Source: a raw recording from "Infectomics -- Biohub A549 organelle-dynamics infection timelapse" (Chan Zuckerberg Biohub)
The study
Live A549 human lung adenocarcinoma cells carrying fluorescent reporters were imaged in 3D over time on Mantis, a combined label-free and light-sheet fluorescence microscope. Three conditions were filmed: uninfected (no virus or vehicle added), dengue virus at MOI 5 and Zika virus at MOI 5, 81 fields each.

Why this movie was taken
It is one field of the Zika well, recorded as part of a survey of organelle dynamics during infection; nobody chose it for what it shows, and it may be uneventful. Left panel: fluorescence, green = CAAX-mScarlet (plasma membrane), magenta = H2B-IFP (nucleus). Right panel: label-free phase of the same field, one plane. No channel reports which cells are infected. There are 11 frames, 120 min apart, from 5 h to 25 h after infection (taking the archive's 'hours post perturbation' as the first frame); 0.260 µm per pixel. Fluorescence is a projection that may not span the cells' whole depth, with gamma 0.7 and fixed contrast; the brightest parts can saturate. Bleaching, drift and focus are uncorrected. Fields of one well can overlap, so they are not independent replicates.

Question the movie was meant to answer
Do cell shape, plasma membrane, nuclei, or cell number and attachment change between 5 and 25 h after Zika virus is added, and if so, how and when?

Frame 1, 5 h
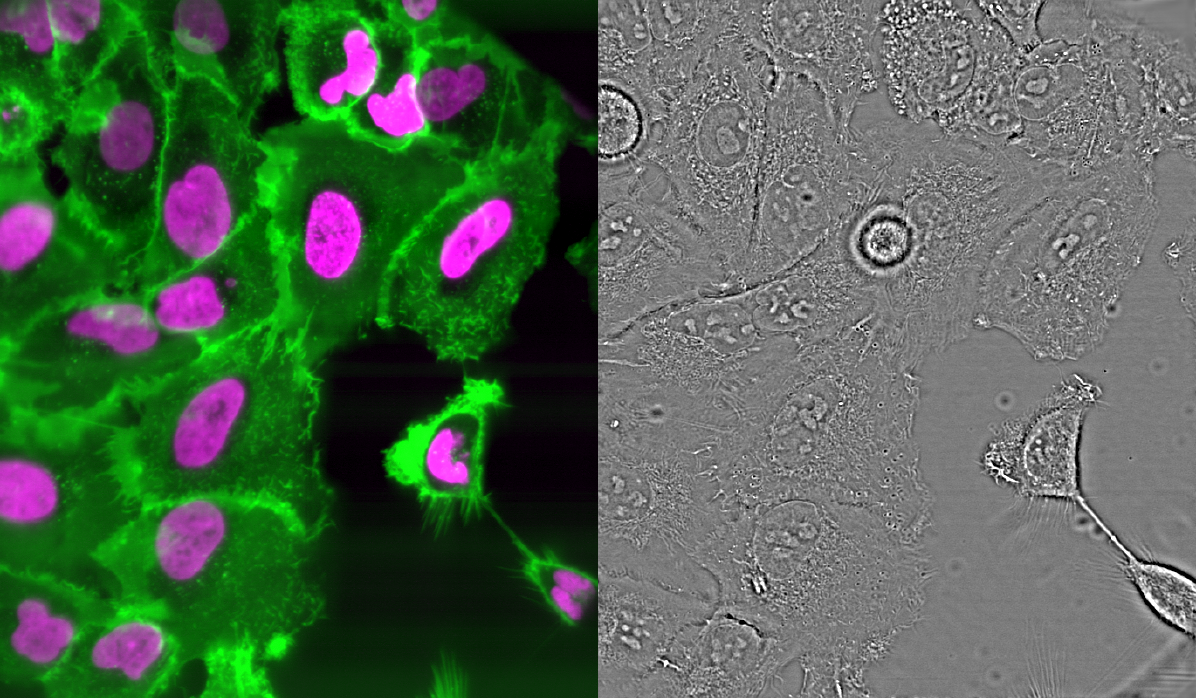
These are A549 cells, a human lung epithelial line that grows as a flat, adherent sheet. CAAX-mScarlet is lipid-anchored to the inner face of the plasma membrane and outlines edges, folds and protrusions, while H2B-IFP marks chromatin. In other work, Zika virus enters by endocytosis, fuses from acidified endosomes and replicates on remodelled ER. In A549 cells an epidemic strain caused no detectable death before 48 h, whereas a faster strain began apoptosis in about 10% of infected cells by 24 h (PMC6912272). The movie asks whether shape, adhesion, nuclei or cell number change by 25 h. Nothing marks infected cells, so any one cell's status is unknown.

At 5 h most cells are well spread and attached. Membrane signal is strong where neighbours meet or overlap, short projections stud the upper surfaces, and the sheet has a broad free margin. Most nuclei are smooth interphase ovals, with nucleoli visible in phase, and no clear mitotic figure is present. Heterogeneity already exists: two cells in the upper cluster have bright, lobed nuclei, one sheet nucleus has a small H2B body beside it, and a small cell in the gap has an indented, crescent-shaped nucleus, fine fibres along its base and a thin tether to another cell. The pair may be recent daughters or cells pulling apart. Two round, refractile bodies, one over a few specks of H2B signal, may be dead, loosely attached or rounded for division, since chromatin in a tall cell can lie outside the projection. Such early features cannot be assigned to the virus.

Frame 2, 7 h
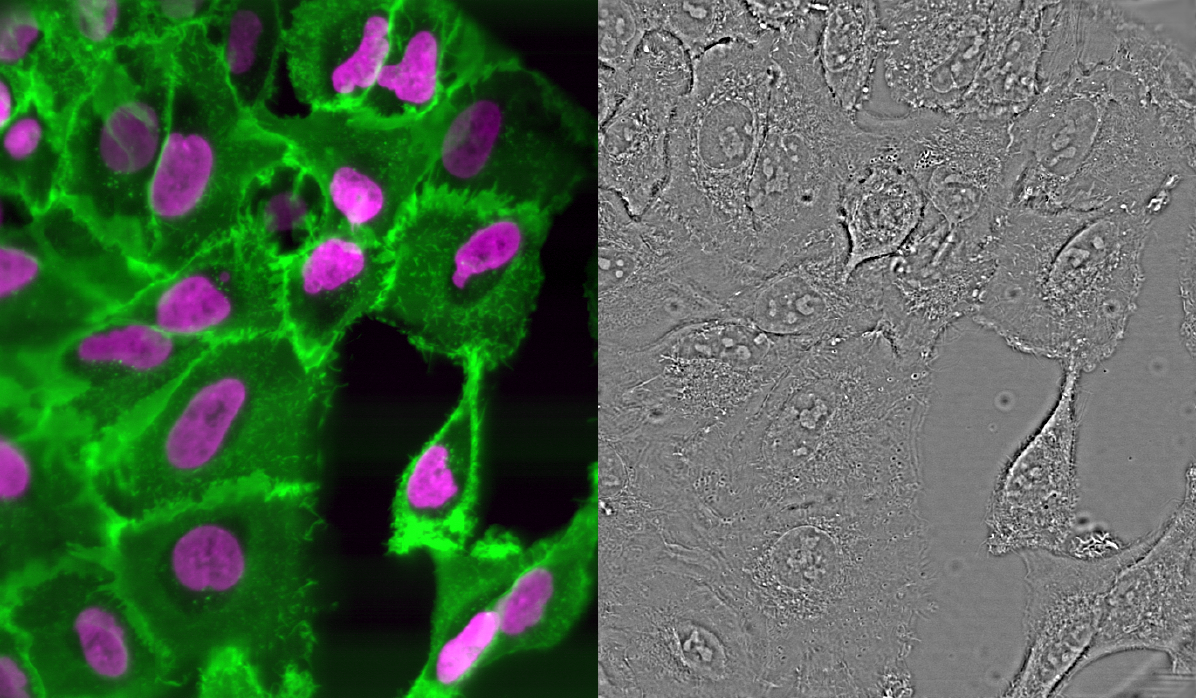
The epithelium stays attached and motile, and it is probably still dividing. Near the free margin, one broad cell with a single large nucleus at 5 h has given way to two smaller cells, each with a compact nucleus. The two nuclei carry almost equal H2B signal, and one is drawn to a point aimed at its partner, as when a chromatin bridge still holds sister nuclei together. This fits mitosis and respreading within the 2 h gap, although division itself was not captured.

The small cell in the gap has lost its thin tether and become polarised. A narrow process now joins it to the sheet, while a thick, ruffled, CAAX-rich edge faces the spread cells below, as expected of actin-driven migration. Its nucleus has filled out from a crescent, so that earlier shape was probably reversible deformation.

Both round bodies are gone. An irregular, textured cell with a pointed process and a dim nucleus lies beside the place of one; if they are the same, it was a loosely attached cell now spreading. Where the other stood, at the edge of the view, two small, compact, H2B-bright nuclei now lie, so it may have been a cell rounded for division. Nothing here points to viral damage.

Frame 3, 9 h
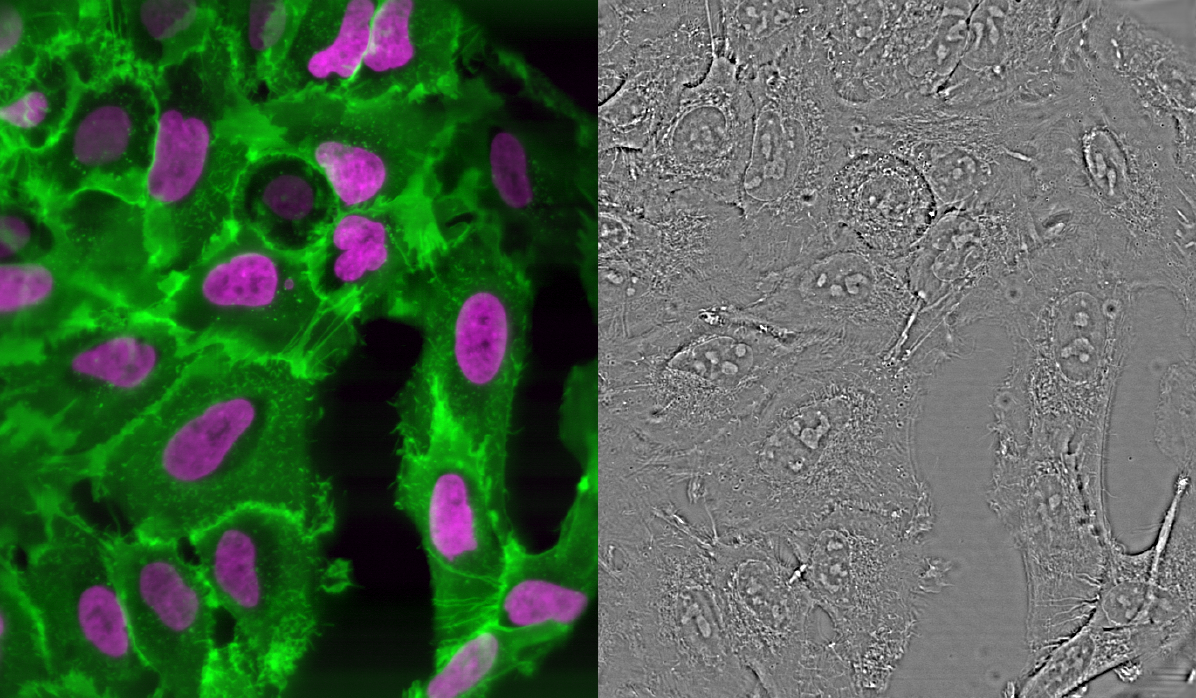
The epithelium is closing its gap by migration. The small cell has flattened: its thick, CAAX-rich ruffles and narrow process have given way to a broad body, while the cell above has stretched down to meet it. Together they bridge the sheet and the cells below. The upper cell's nucleus, which had a tail-like protrusion at 7 h, is now a smooth oval, so that distortion was probably mechanical and reversible.

Near the lower margin, two smaller, similar nuclei occupy the area of one large round nucleus and together carry about the same H2B signal. This suggests another division between frames, though mitosis was not seen.

A thin H2B thread now spans the space between the two nuclei that appeared at 7 h, so they are very probably sisters still joined by a chromatin bridge. One of these cells has pulled back its pointed edge, leaving straight retraction fibres, and its nucleus is deeply notched, perhaps by traction, crowding or pull from the bridge. The textured cell has lost its process and become a low-CAAX disc, but retains an intact nucleus, supporting a living cell rather than a dead one. The small H2B body beside a neighbouring nucleus, present since 5 h, persists and is probably a micronucleus. Adhesion shows no general loss.

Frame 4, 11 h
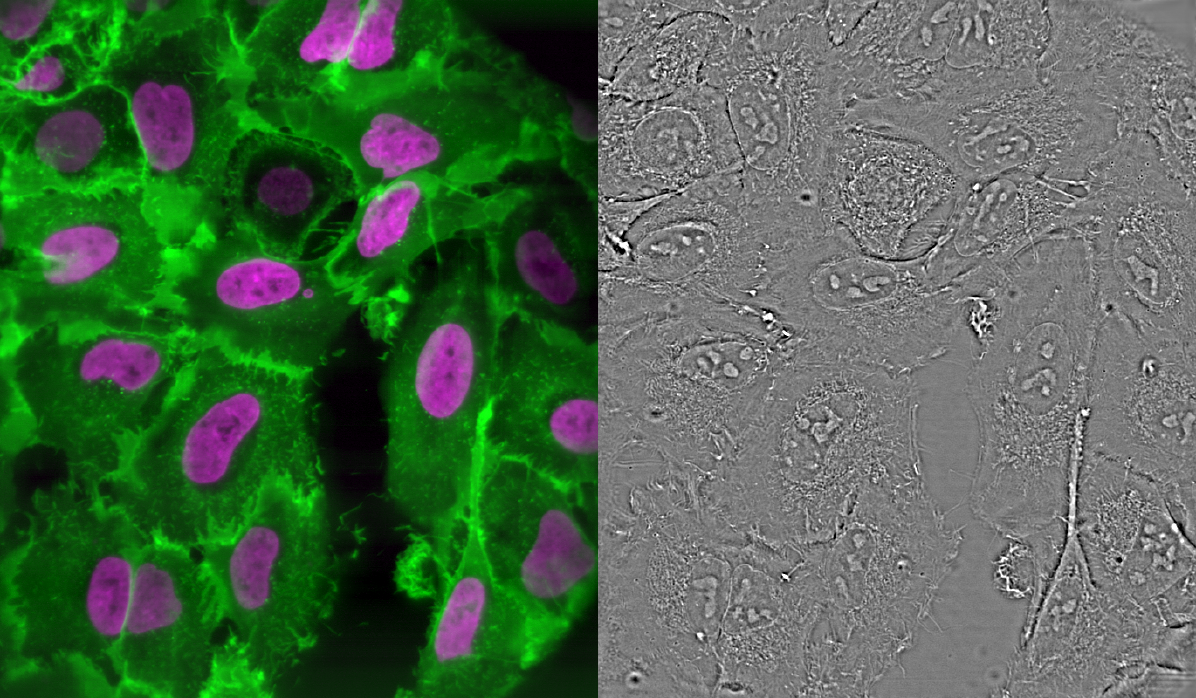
The epithelium is still spreading and rearranging, with no general loss of adhesion. The cell across the gap has broadened toward the sheet, narrowing the cell-free strip, and cells have moved into the second clearing on its far side, so active migration still dominates.

The cell with the deeply notched nucleus has released its retraction fibres, shifted and elongated. Its nucleus is now a smoother oval, so the notch was probably reversible mechanical deformation. The low-CAAX disc has become angular, with a ruffled rim and a few fibres to its neighbour, supporting a living cell that is respreading. The small H2B body has travelled with its nucleus, strengthening the micronucleus interpretation.

A cell near the lower margin bears a long, thick CAAX-rich process, perhaps a tail slow to detach, though its identity across the gap is uncertain. Two crumpled, CAAX-rich bodies at the gap edges lack H2B, so they are probably membrane debris or shed fragments; their source was not seen. None of this is specific to Zika infection.

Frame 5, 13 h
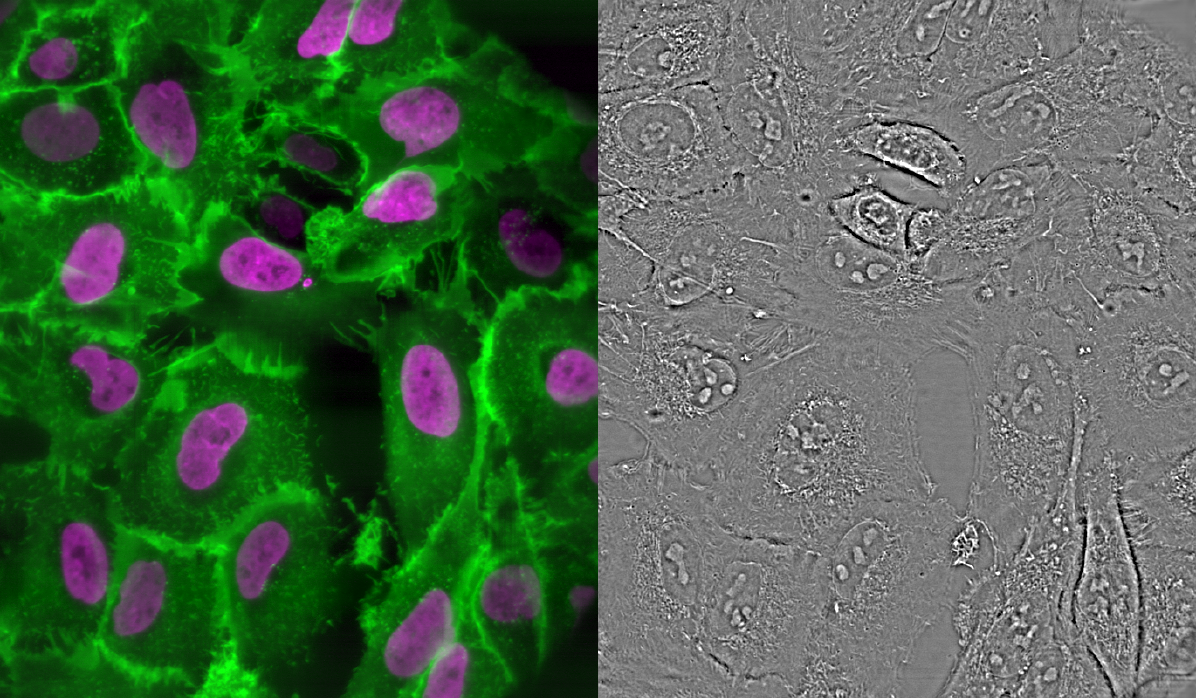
The epithelium is still dividing and closing its gaps. Where the low-CAAX disc lay at 11 h, two smaller, thicker cells now sit apart, both with the same weak CAAX and H2B signal. Two cells sharing that unusual reporter level are probably its daughters, so the cell most likely entered and completed mitosis between frames, though division itself was not seen. This strongly supports a living cell, and their compact, phase-dark edges fit incomplete respreading.

The cells flanking the main gap now meet at its upper end and have advanced below, reducing it to a narrow slit. The cell with the long process has broadened into a ruffled front while keeping a CAAX-rich extension, so a leading or contact process is as likely as the slow tail I proposed. Beside it, a narrow, thick cell has appeared, either contracted or newly arrived.

The micronucleus looks smaller and more irregular, perhaps from chromatin compaction. There is no widespread rounding or detachment.

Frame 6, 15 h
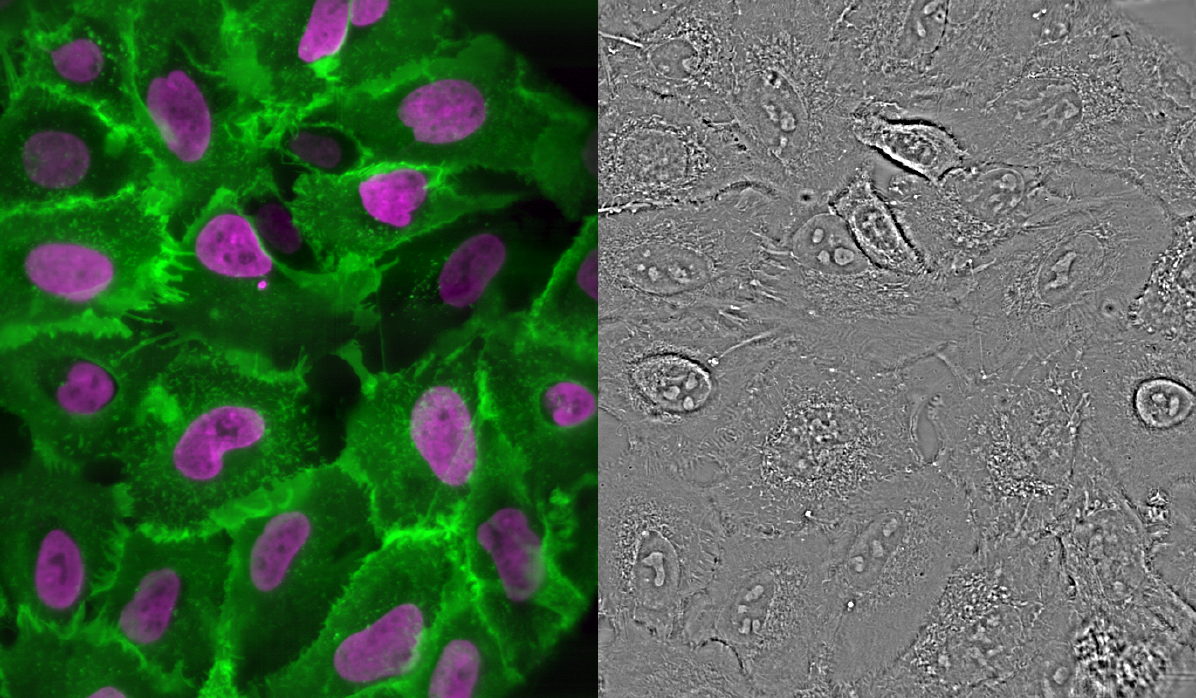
The epithelium has nearly sealed its main gap. The flanking cells have advanced lamellae around it, leaving only a small pocket, and a low-CAAX cell has shifted toward the closing margin and spread beneath a thin membrane thread. The crumpled CAAX-rich body is gone from the gap edge, by clearance or drift. The narrow, thick cell has probably flattened, which favours temporary contraction. The two sister nuclei are still tied by a fine H2B thread while their cells stay spread.

The low-CAAX daughters remain compact. One presses against the micronucleated cell, whose nucleus has flattened along that contact.

Two previously spread cells now have smaller, rounder nuclei inside sharp phase outlines. Their visible nucleoli argue against full mitosis, so early mitotic rounding, local contraction or stress are all possible.

The bilobed nucleus has become clearly kidney-shaped near a dense granular zone. In other work on A549 cells, Zika replication vesicles gathered on one side of the nucleus in most infected cells by 24 h (PMC13288479). Such a mass could press on the nucleus, but earlier notches here resolved spontaneously. A coarse granular body without clear H2B has appeared near the lower margin, perhaps debris. General detachment remains absent.

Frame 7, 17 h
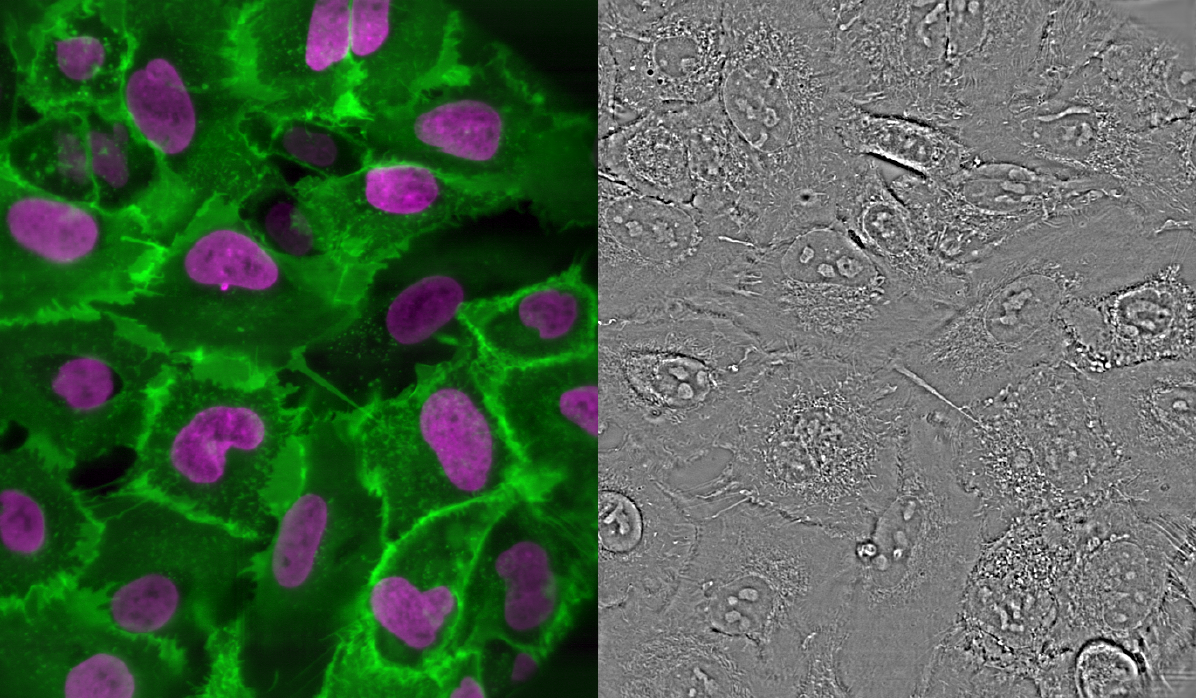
The epithelium has filled the pocket in its main gap: the cell below pushed a lamella up into it, and its nucleus elongated along that path. A taut CAAX-rich strand still spans neighbours above, probably drawn out as they shifted, while a smaller clearing elsewhere has widened.

A weakly H2B-labelled cell in the upper cluster has been replaced by two smaller, equally dim nuclei with a CAAX boundary between them, probably daughters of an uncaptured division. The two rounded cells at 15 h have begun flattening with single nuclei, favouring transient contraction over mitosis. One low-CAAX daughter has also flattened, and the nucleus it pressed has rounded out; the micronucleus now abuts that nucleus.

The kidney-shaped nucleus has deepened into a horseshoe, and another near the lower margin has become heart-shaped beside dense granules. Persistence makes perinuclear crowding, possibly by viral replication compartments, more plausible, but traction or organelle clustering could do the same. General detachment remains absent.

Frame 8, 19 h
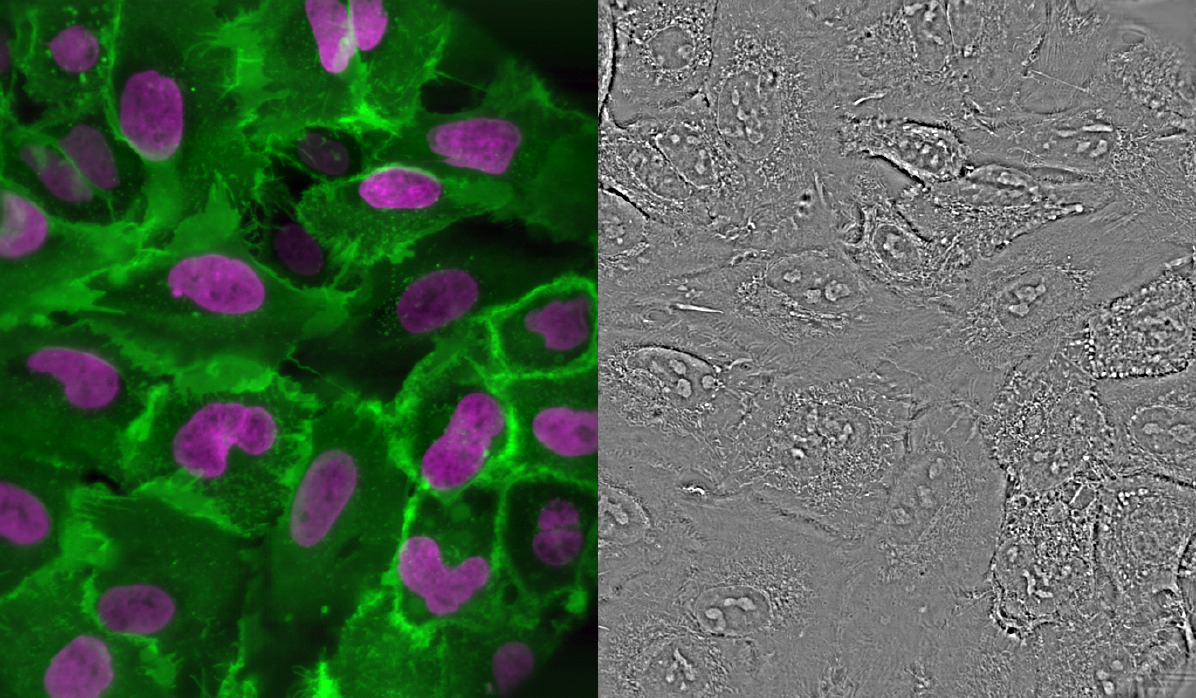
The epithelium keeps sealing its clearings, but several cells along one side are now changing together. The clearing that had widened by 17 h has shrunk to a slit as neighbouring lamellae converged. The taut CAAX-rich strand has given way to a thin, slack thread, so its tension was released by detachment or retraction.

Nuclear indentation is spreading to more cells. The horseshoe persists, the heart-shaped nucleus has become a deep V, and nearby nuclei have become waisted or irregular. Their cells have thick CAAX borders and coarse phase granules, and some look smaller and thicker, suggesting local contraction with crowding of organelles around the nucleus. Zika replication compartments could contribute, but compression and stress remain alternatives without an infection marker. A spread cell elsewhere now has a comma-shaped nucleus with little such granularity, so traction alone may suffice there.

A furrowed nucleus beside the V is different. Its H2B area has fallen from about 250 to 140 µm², its chromatin is coarsely mottled, and its nucleoli are indistinct in phase. It is probably entering or just leaving mitosis rather than being injured.

The micronucleus remains at the edge of its nucleus. There is no general detachment.

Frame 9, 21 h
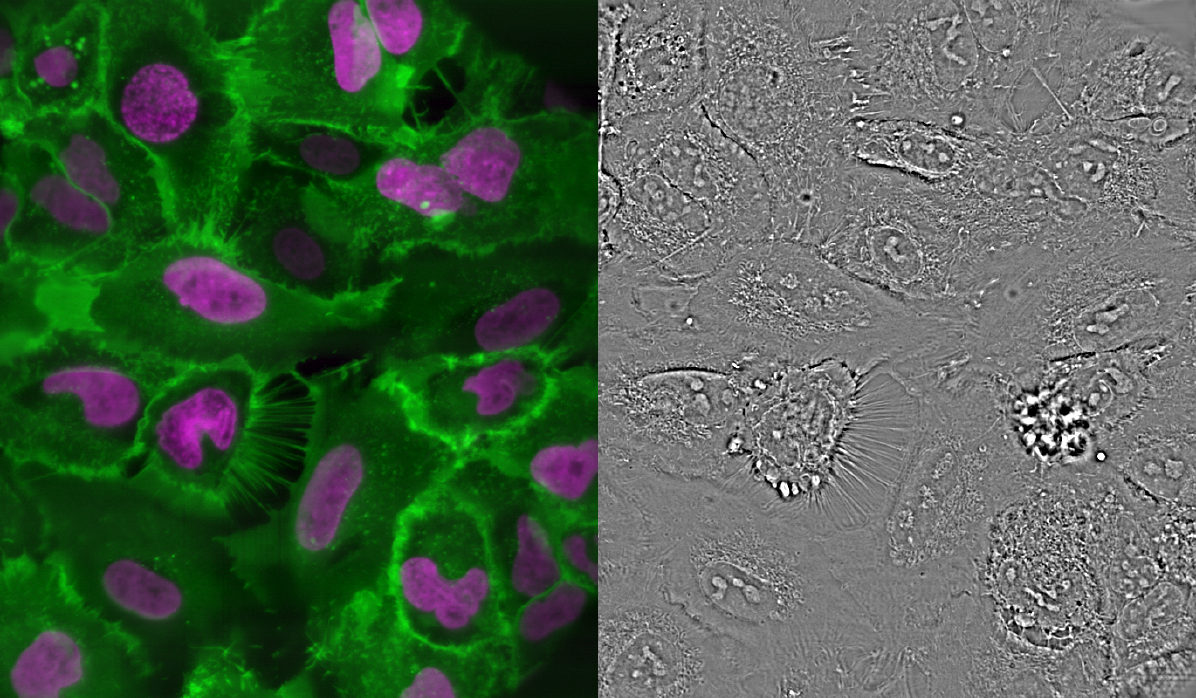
The cluster of cells with indented nuclei is now contracting, and at least one may have been lost. The horseshoe-nucleus cell has pulled its body in from its neighbour, leaving a fan of straight, CAAX-rich retraction fibres still anchored, so contractility is outpacing adhesion release. Its nucleus has shrunk by about a fifth, become H2B-brighter and folded, and bright blebs line the cell's far edge in phase. Earlier distortions here reversed, but this looks more like injury.

The waisted-nucleus cell can no longer be found with confidence. A refractile granular mass lies near its former place, without clear H2B, so it probably died or rounded out of the fluorescence projection; only one irregular nucleus remains beside it. The V-shaped nucleus persists in a compact, granular cell. Virus-induced damage is now more plausible, though unproven without an infection marker.

Proliferation continues beside these cells. The mottled, furrowed nucleus next to the V has given way to two nuclei of similar weak H2B signal, with nucleoli in phase and a CAAX boundary between them, so that cell has very probably divided. In the upper sheet, another nucleus has become round with mottled H2B and indistinct nucleoli, fitting prophase. Most other cells remain spread.

